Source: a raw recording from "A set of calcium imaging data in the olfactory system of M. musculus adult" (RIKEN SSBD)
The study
The authors use in vivo two-photon GCaMP imaging in adult mice at several stages of the olfactory system (sensory neurons, their axon terminals in glomeruli, mitral/tufted cells), comparing activity during nasal airflow and during odors at several dilutions.

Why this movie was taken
It is one of many recordings in this collection, not picked for what it shows. Mitral/tufted cells (dendrites in glomeruli, inferred) express the calcium sensor GCaMP3. The mouse is tracheotomized, with artificial sniffing, one cycle per 0.6 s (inferred). Odor: ethyl hexanoate 1:100 (from the file label) for 12 s; onset about 55 s is inferred, so the end would be about 67 s. Both panels show the same 207 x 32 µm strip, 0.66 µm per pixel. Top: fluorescence. Bottom: dF/F against the 48-53 s mean: black no change, red +30%, yellow +80%, white +150% or more, blue -25%, cyan -50%. 263 frames, 0.106 s apart, each the mean of 3 scans, from 48.0 to 75.8 s of 81 s. Smoothing limits fine detail; motion and bleaching are uncorrected, detector offset not subtracted. Individual glomeruli are not labelled.

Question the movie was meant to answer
Does the calcium signal in this strip change around the odor exposure, and if so where, when and in which direction?

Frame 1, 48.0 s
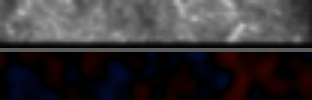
Mitral and tufted cells, the output neurons of the olfactory bulb, send apical dendrites into glomeruli, where they branch into tufts (inferred to be the tissue here). Sensory neurons sharing one odorant receptor converge on each glomerulus and release glutamate onto these tufts, while periglomerular and short-axon cells supply inhibition. GCaMP3 brightens when calcium enters the dendrites through voltage-gated channels and glutamate receptors, so it reports excitation well; suppression shows only where resting activity leaves calcium to lose. In other studies airflow alone drives some glomeruli, probably through mechanically sensitive sensory neurons, so the artificial sniffing may already be supporting ongoing activity. Ethyl hexanoate, a fruity ester, will test whether odor adds to this activity, leaves it unchanged or suppresses it through lateral inhibition.

For now the dendrites are at their pre-odor baseline. Resting GCaMP3 fluorescence fills most of the strip as a diffuse neuropil with a few brighter strands and spots, probably thicker dendrites or densely labelled processes. Calcium deviates only weakly, in small patches of both signs, with slightly more gain toward one end. That fits noise, small movement or modest spontaneous activity, and since this frame falls inside the reference window, near-zero change is partly built in.

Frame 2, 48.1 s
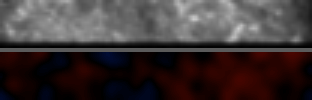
The dendrites remain at their pre-odor baseline, with no clear response in this tenth of a second. GCaMP3 fluorescence is slightly higher across much of the strip, mostly in the half containing the bright oblique process (about +4%, against +1% elsewhere), while small patches elsewhere have changed sign. These deviations are well below +30% and comparable to the scatter already present, so they don't establish a calcium event.

If the broad, weak gain is real, it could be the start of a sniff-locked rise: each airflow cycle would deliver a brief pulse of sensory input, and many tufts would gain calcium together. GCaMP3 is slow, with a decay of a few hundred milliseconds in other cells, so weak input at a 0.6 s rhythm would appear as a shallow ripple. A slight tissue shift or focus change could look the same. A rise and fall repeating about every six frames would favor the nasal airflow as the pacemaker. The mouse breathes through its trachea, so breathing itself has no reason to share the artificial sniff rhythm, although pressure pulses in the nose might still nudge the tissue.

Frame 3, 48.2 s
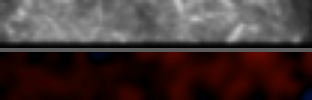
The dendrites are still at baseline, but the faint calcium gain has become more uniform: nearly all the patches that sat below the reference have returned to it or slightly above, including in the half away from the bright oblique process. Every deviation remains well below +30%, and the strongest patches have moved rather than grown in place, so no single tuft or glomerulus stands out as active.

A shared rise fits weak airflow-driven input reaching many tufts at once, with GCaMP3 adding calcium signal slowly over successive frames. It is only the third frame, though, and less than one sniff cycle has passed, so a rhythm cannot be judged yet. Tissue movement is a real competitor: the oblique process looks crisper while a bright spot nearby has dimmed, as a small shift in focal plane would produce. A fall back across the whole strip within the next few frames would support a cyclic cause, neural or mechanical.

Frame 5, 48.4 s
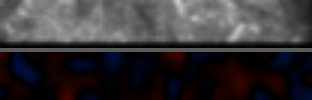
The dendrites have lost the faint shared calcium gain. It held across most of the strip for about another tenth of a second, then gave way to a patchwork of small deviations of both signs, close to the first frame's state. No tuft or glomerulus stands out, so this is still pre-odor baseline.

This is the fall back that a cyclic cause predicts. Much of the drop, about 4% of baseline, came in a single step of about 0.1 s. That speed doesn't settle the cause: GCaMP3 signals decay in roughly 0.2 to 0.25 s in beating heart cells [PMC4630588], so a brief pause in weak airflow-driven input could produce a loss this small this quickly. A small change in focal depth could too. Sideways movement is an unlikely source, because the bright strands keep their positions to within about 0.1 µm while the signal changes. Only a repeat near 0.6 s would show the airflow rhythm.

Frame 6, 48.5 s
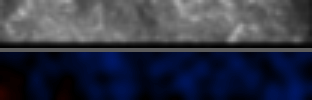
The dendrites have slipped as a group slightly below their baseline: most patches that were above the reference a tenth of a second ago are now weakly below it, by about 3 to 5%, leaving only faint gains near the end away from the bright oblique process. The dip is far shallower than -25% and no tuft or glomerulus leads it, so this is not local suppression, and odor is still several seconds away.

A shared weak gain followed by a shared weak dip is what a sniff-locked ripple would look like against a mean taken over several cycles, with calcium being cleared between pulses of airflow-driven input. The bright spots in the half with the oblique process have faded into the neuropil without moving sideways. That could mean a slightly different depth is in focus, or that densely labelled dendrites are losing calcium faster than the haze around them. A return to shared gain over the next few frames would support a rhythm, but not separate these causes.

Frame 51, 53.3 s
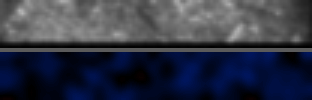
The mitral and tufted cell dendrites have held their pre-odor baseline through nearly five more seconds of artificial sniffing, but with a clear ripple. Calcium rises and falls about every 0.6 s, matching the airflow cycle, and the ripple is about twice as large in the half with the oblique process (roughly ±4%) as in the other half (±2%). The two halves usually move in phase. No tuft or glomerulus has gained or lost calcium lastingly, and there is no obvious bleaching or slow drift to confuse with an odor response.

The ripple is not always shared evenly. At 51.8 s and again at 52.4 s, the oblique-process half rose to about +9 and +12% while the other half stayed near +3 and +1%, and the second gain faded out at the dark oblique gap. A movement of the whole strip would not respect that border. Airflow alone is therefore probably exciting these tufts more than their neighbours, as expected if receptor neurons sense air movement. Strands hold their lateral positions, although a contribution from focus cannot be excluded. An odor response must outlast or clearly exceed this ripple.

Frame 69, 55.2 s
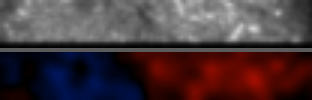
The tufts in the half containing the oblique process have probably begun responding to odor, though this first step alone cannot show it. Through 55.1 s their calcium signal sat about 7% below baseline, then within one 0.1 s step nearly this whole half rose to about +11%, strongest near the bright spot beside the process at about +20%. The other half stayed weakly negative, within its usual ripple, so suppression there isn't established.

The rise stops near the dark oblique gap in the neuropil, which may mark a border between glomeruli. Probably a sniff has carried ethyl hexanoate to receptor neurons feeding one side, and their glutamate is depolarizing many tufts together, opening calcium channels. GCaMP3 can rise this quickly, though it decays slowly. The level itself is no higher than the strongest airflow ripple, which reached about +12% at 52.4 s on the same side of the same gap. The sudden step of nearly 18% is what sets it apart. Because odor onset is inferred, timing alone cannot prove the cause; persistence or growth over later sniffs would.

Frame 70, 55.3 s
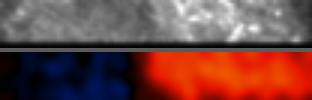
The tufts in the half with the oblique process are now clearly excited. Their calcium signal climbed from well under +30% to roughly +30 to +45% in a single 0.1 s step, far beyond the earlier ripple. Neuropil and bright strands rose together and stayed in place, so movement can't explain most of this, which strengthens the previous note's tentative reading of a response.

Such a fast, nearly even rise suggests that many dendrites share one synchronous input. Probably receptor neurons of one type released glutamate during a sniff carrying ethyl hexanoate, and excitation spread among sister tufts through gap junctions and glutamate spillover, as known from other work. The gain falls off steeply beside the dark oblique gap, and the active neuropil itself now stands out there, supporting a glomerular border. Across it, the tufts stay at or slightly below baseline, within their usual ripple, so they share neither the excitation nor any proven lateral inhibition.

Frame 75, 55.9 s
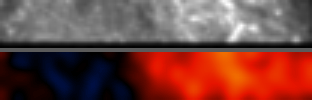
The excited tufts are now following the sniff cycle. Their calcium signal peaked at 55.4 s, averaging about +48% with the strongest dendrites above +60%, sank over about 0.3 s to roughly +20 to +25%, and has just turned upward again to about +30 to +40%. The two rises began about 0.6 s apart, matching one airflow cycle. Probably each inhalation delivers ethyl hexanoate and a burst of receptor-neuron glutamate, then calcium is cleared as input pauses, perhaps helped by periglomerular inhibition.

This decline suits GCaMP3's decay of a few hundred milliseconds, and the tufts never returned to baseline, so the next burst adds to leftover calcium. The renewed rise is strongest in a band by the oblique process, where dendrites may be denser or more strongly driven. The fall and rise are confined to the same side of the dark gap: the tufts across it stay within about 3% of baseline throughout. Movement of the tissue would have modulated both sides, so the rhythm is mostly neural.

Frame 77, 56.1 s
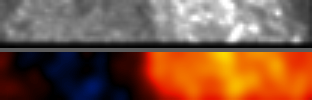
The second sniff has driven the excited tufts slightly higher than the first. Their calcium signal climbed to about +45 to +55% across most of the active side, against +48% on average at the first peak, and to about +60 to +65% in the band by the oblique process, where the strongest dendrites reach about +75%. Most of the rise came in the first 0.1 s, then it slowed, as expected if a brief burst of receptor-neuron glutamate is ending. The new burst adds to calcium left from the last sniff; odor still building up in the nose could also contribute, and GCaMP3's cooperative calcium binding [PMC4630588] may exaggerate the growth.

The band may hold more strongly driven dendrites, or simply thick, well-labelled ones whose signal is less diluted by background. The border at the dark gap has sharpened because only one side gained, so a glomerular boundary looks more likely. Across it, weak negative patches keep shifting, so lateral inhibition remains unproven.

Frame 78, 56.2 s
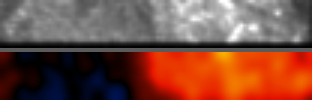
The excited tufts have passed their second peak and are already losing calcium. In one 0.1 s step the active side fell from about +50% to about +40% on average, and the band by the oblique process from about +60% to about +50%. The two peaks lie about 0.6 s apart, one airflow cycle, so sniff-locked input still fits best.

The whole active side fell together, as expected if receptor-neuron glutamate release paused between inhalations while pumps and exchangers cleared calcium from the dendrites. Periglomerular inhibition may shorten each burst, but isn't needed: losing about a fifth of the signal in 0.1 s suits GCaMP3's decay of a few hundred milliseconds. The band stays highest, so its stronger signal isn't a one-frame flicker.

The border at the dark gap holds its position. Across it, weak patches of both signs rearranged while the average stayed within 1% of baseline, so neither a dip nor a gain can be claimed there at this moment.

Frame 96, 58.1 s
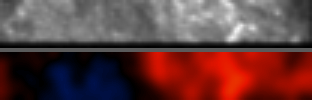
The excited tufts have settled into a repeating response to each sniff. A third peak at 56.6 s averaged about +52%, the highest so far, and the next two reached only about +42 to +44%. Over the latest cycle their calcium signal rose from about +20% at 57.5 s to about +44% at 57.8 s, then fell back to about +21%. The band by the oblique process still leads. Peaks at 56.1 and 57.8 s fit three airflow cycles, so growth over the first sniffs has given way to a slight decline. Probably each inhalation brings a burst of receptor-neuron glutamate, balanced by calcium clearance before the next. The signal halves within about 0.2 s as each burst ends. Fine spots lose contrast at the same time, as bright dendrites would when they lose calcium faster than the haze around them.

Across the dark gap, the tufts average only 1 to 2% below baseline, too little to call a dip by itself. But their own faint 0.6 s ripple, about ±2% before odor, has shrunk to about ±0.5% since the response began, although the airflow continues. That is a better sign of suppression than the dip. Lateral inhibition, or receptor neurons inhibited by the odor, could quiet their airflow-driven input.

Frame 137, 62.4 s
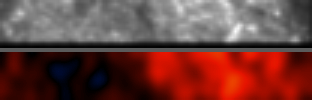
The excited tufts are still answering each sniff about seven seconds into the response, but more weakly. Peaks that reached about +48 to +52% over the first three sniffs now average about +31 to +41%, and the cycle average has fallen from about +37% to about +26%. In the latest cycle their calcium signal peaked at 62.0 s, around +39% with the band by the oblique process near +50%, sank to about +16% by 62.3 s and has just turned upward. This peak falls 4.2 s after the one at 57.8 s, seven airflow cycles, so the rhythm has kept its timing while its mean level faded.

The loss of nearly a third suggests that receptor neurons are adapting or that periglomerular inhibition is growing; in other work, adaptation over repeated inhalations is common in the glutamate reaching these dendrites [PMC8059884]. Each burst above its trough is still nearly as large as before, so much of the fading is in the calcium that persists between sniffs.

Across the dark gap, the average has edged from slightly below baseline to about +3%, and the small negative patches are breaking up. Their sniff ripple remains weaker than before odor, so these tufts are still not following the airflow as they did.

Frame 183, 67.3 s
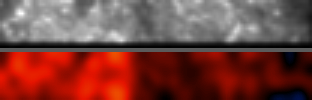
The tufts on the two sides of the dark gap have swapped roles, close to the inferred end of odor. The previously excited side had faded to peaks of about +27 to +28% over the last sniffs, then fell to about +8 to +10% after 66.9 s. Its next rise should be well under way by now but hasn't appeared, so ethyl hexanoate drive has probably stopped or weakened sharply.

The tufts across the gap first crept up, from about +3% to +5 to +9% over the last few seconds of odor; slow tissue drift of about 1 µm over the same period makes that small rise uncertain. Then, within about 0.4 s, they climbed to about +27% on average, with the strongest spots above +40%. Neuropil and bright spots brightened together and the gain stops sharply at the gap, so this is neural rather than movement, and two separate glomeruli look likelier still.

An off-response fits best. These tufts had lost much of their faint sniff ripple during odor, so release from suppression, whether periglomerular and short-axon inhibition or inhibition of their receptor neurons, is a natural explanation. Off-responses tied to odor removal are known in neurons around glomeruli [PMC3578271]. An airflow change at the switch could also contribute. Later sniffs will show whether it repeats.

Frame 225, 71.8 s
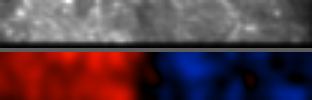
The two glomerular regions now sit on opposite sides of baseline. The late-excited tufts went on climbing to about +40% at 68.0 s, then declined over the next few seconds. They are still elevated 4.5 s after 67.3 s, swinging over the latest sniff from about +17% up to +26% and back to +20%, with a 0.6 s ripple larger than before odor. So the off-response is neither a single flicker nor, probably, one brief rebound from inhibition; prolonged disinhibition or delayed receptor-neuron input fits better.

The odor-excited tufts dropped below baseline by 67.7 s, less than a second after their last burst, and have stayed there, averaging about -6 to -9% and reaching about -12% at 71.3 s; they sit near -6% now. Their 0.6 s ripple has shrunk to about half its pre-odor size. A lasting dip together with a weaker ripple suggests that resting, airflow-driven activity is suppressed. Adapted receptor neurons, lingering periglomerular inhibition or lateral inhibition from the active neighbour could each cause it. Bleaching, tissue drift or blood-volume changes may deepen the dip, but would not readily shrink the ripple while it grows next door.

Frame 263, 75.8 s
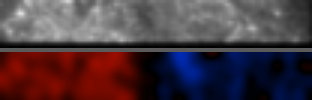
The off-response is fading, while suppression persists across the gap. In the late-excited tufts, the cycle average has dropped from about +18% to about +11%, with the latest trough near +6% around 75.5 s. They have just rebounded to about +14%, and their 0.6 s ripple is still larger than before odor, so sniff-linked input remains strong even as its mean level declines. Probably the delayed input or disinhibition is wearing off, returning them toward baseline.

The odor-excited tufts average about -8%, sinking to about -12% at their trough, deepest just inside the gap at about -20 to -25%, and now sit near -5%. Their dip hasn't clearly eased as their neighbour's activity fell, which gives no support to the idea that this neighbour is inhibiting them. Receptor adaptation or slow local inhibition fits better, though bleaching, drift or blood-volume changes could contribute. Both regions fell and rose together, as expected if the same airflow cycle drives them.

Overall, one region responded during odor, faded, and then went below baseline with a weaker sniff ripple; the other lost much of its sniff ripple during odor and gained calcium only around odor's inferred end.

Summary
Mitral and tufted cell dendrites receive receptor-neuron glutamate within glomeruli, and GCaMP3 reports the calcium that enters when they are excited. From 48 to 55.1 s the dendrites stayed near baseline with a ripple at the 0.6 s airflow rhythm, about twice as large on the oblique-process side of a dark gap; at 52.4 s that side alone reached about +12%. This is probably airflow-driven input. At 55.2-55.3 s the tufts on that side were excited together, with sniff peaks averaging about +50% (up to about +80% in the strongest dendrites). Their calcium rose and fell with each sniff, probably because each inhalation delivered a new burst of glutamate before the last calcium had cleared. Peaks faded to about +27% by the last sniffs near 67 s. Meanwhile the tufts across the gap lost most of their own faint ripple.

From about 67 s this drive stopped and the tufts across the gap rose, to +27% at 67.3 s and about +40% at 68.0 s. Their activity was fading by 75.8 s, while the odor-excited tufts had fallen about 8% below baseline. Two glomeruli, or groups of them, with different inputs probably meet at the gap. Three other trials of the same strip show the same sequence.

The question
Yes: calcium changes around the odor, in both directions, and differently on the two sides of the gap. The oblique-process side rises from 55.2 s, is clear at 55.3 s and stays elevated, while fading, to about 67 s (55.9, 56.1, 58.1 and 62.4 s). Its roughly 12 s duration matches the odor. It then falls below baseline by 67.7 s (71.8, 75.8 s). The other side shows little change in mean level at first, but its sniff ripple shrinks from about ±2% to ±0.5%; it creeps up to +5 to +9% late in odor, rises steeply near odor end (67.3 s) and remains weakly elevated at 75.8 s.

The answer is clear for the excitation, its location and the late rise, all of which repeat in four trials. It is partial for the dip and the slow creep: odor timing is inferred, no odor-free control was available, and slow sideways tissue drift of about 1 µm during odor, bleaching and blood-volume changes could alter small signals.

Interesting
1. The quiet tufts were probably suppressed during odor and released at its end. Their sniff ripple fell within the first sniffs in all four trials, then they rose as odor ended. I am sure of the rise and fairly sure of the lost ripple, unsure of the cause. Lateral inhibition or odor-inhibited receptor neurons could do it; in other work, suppression of these cells usually accompanies reduced glutamate input [PMC8059884]. Varied odor durations, blank valve switches and imaging of receptor terminals would separate these.

2. The odor-excited tufts dipped by about 8% after odor, to about -20 to -25% in places, and their airflow ripple halved. Receptor adaptation or lasting local inhibition may have reduced airflow-driven resting activity. I am moderately sure, since the dip and weaker ripple appear in all four trials but drift could add to the dip. A no-odor control, stopping airflow and blocking GABA receptors would help.

3. Sniff-linked peaks continued throughout odor while falling to about half their early height, so input is renewed at each inhalation but adapts. The rhythm is mostly neural: it is large on one side of the gap and nearly absent on the other, and strands do not move sideways with it. Changing the sniff rate and imaging a calcium-insensitive marker would test any remaining focus effect.

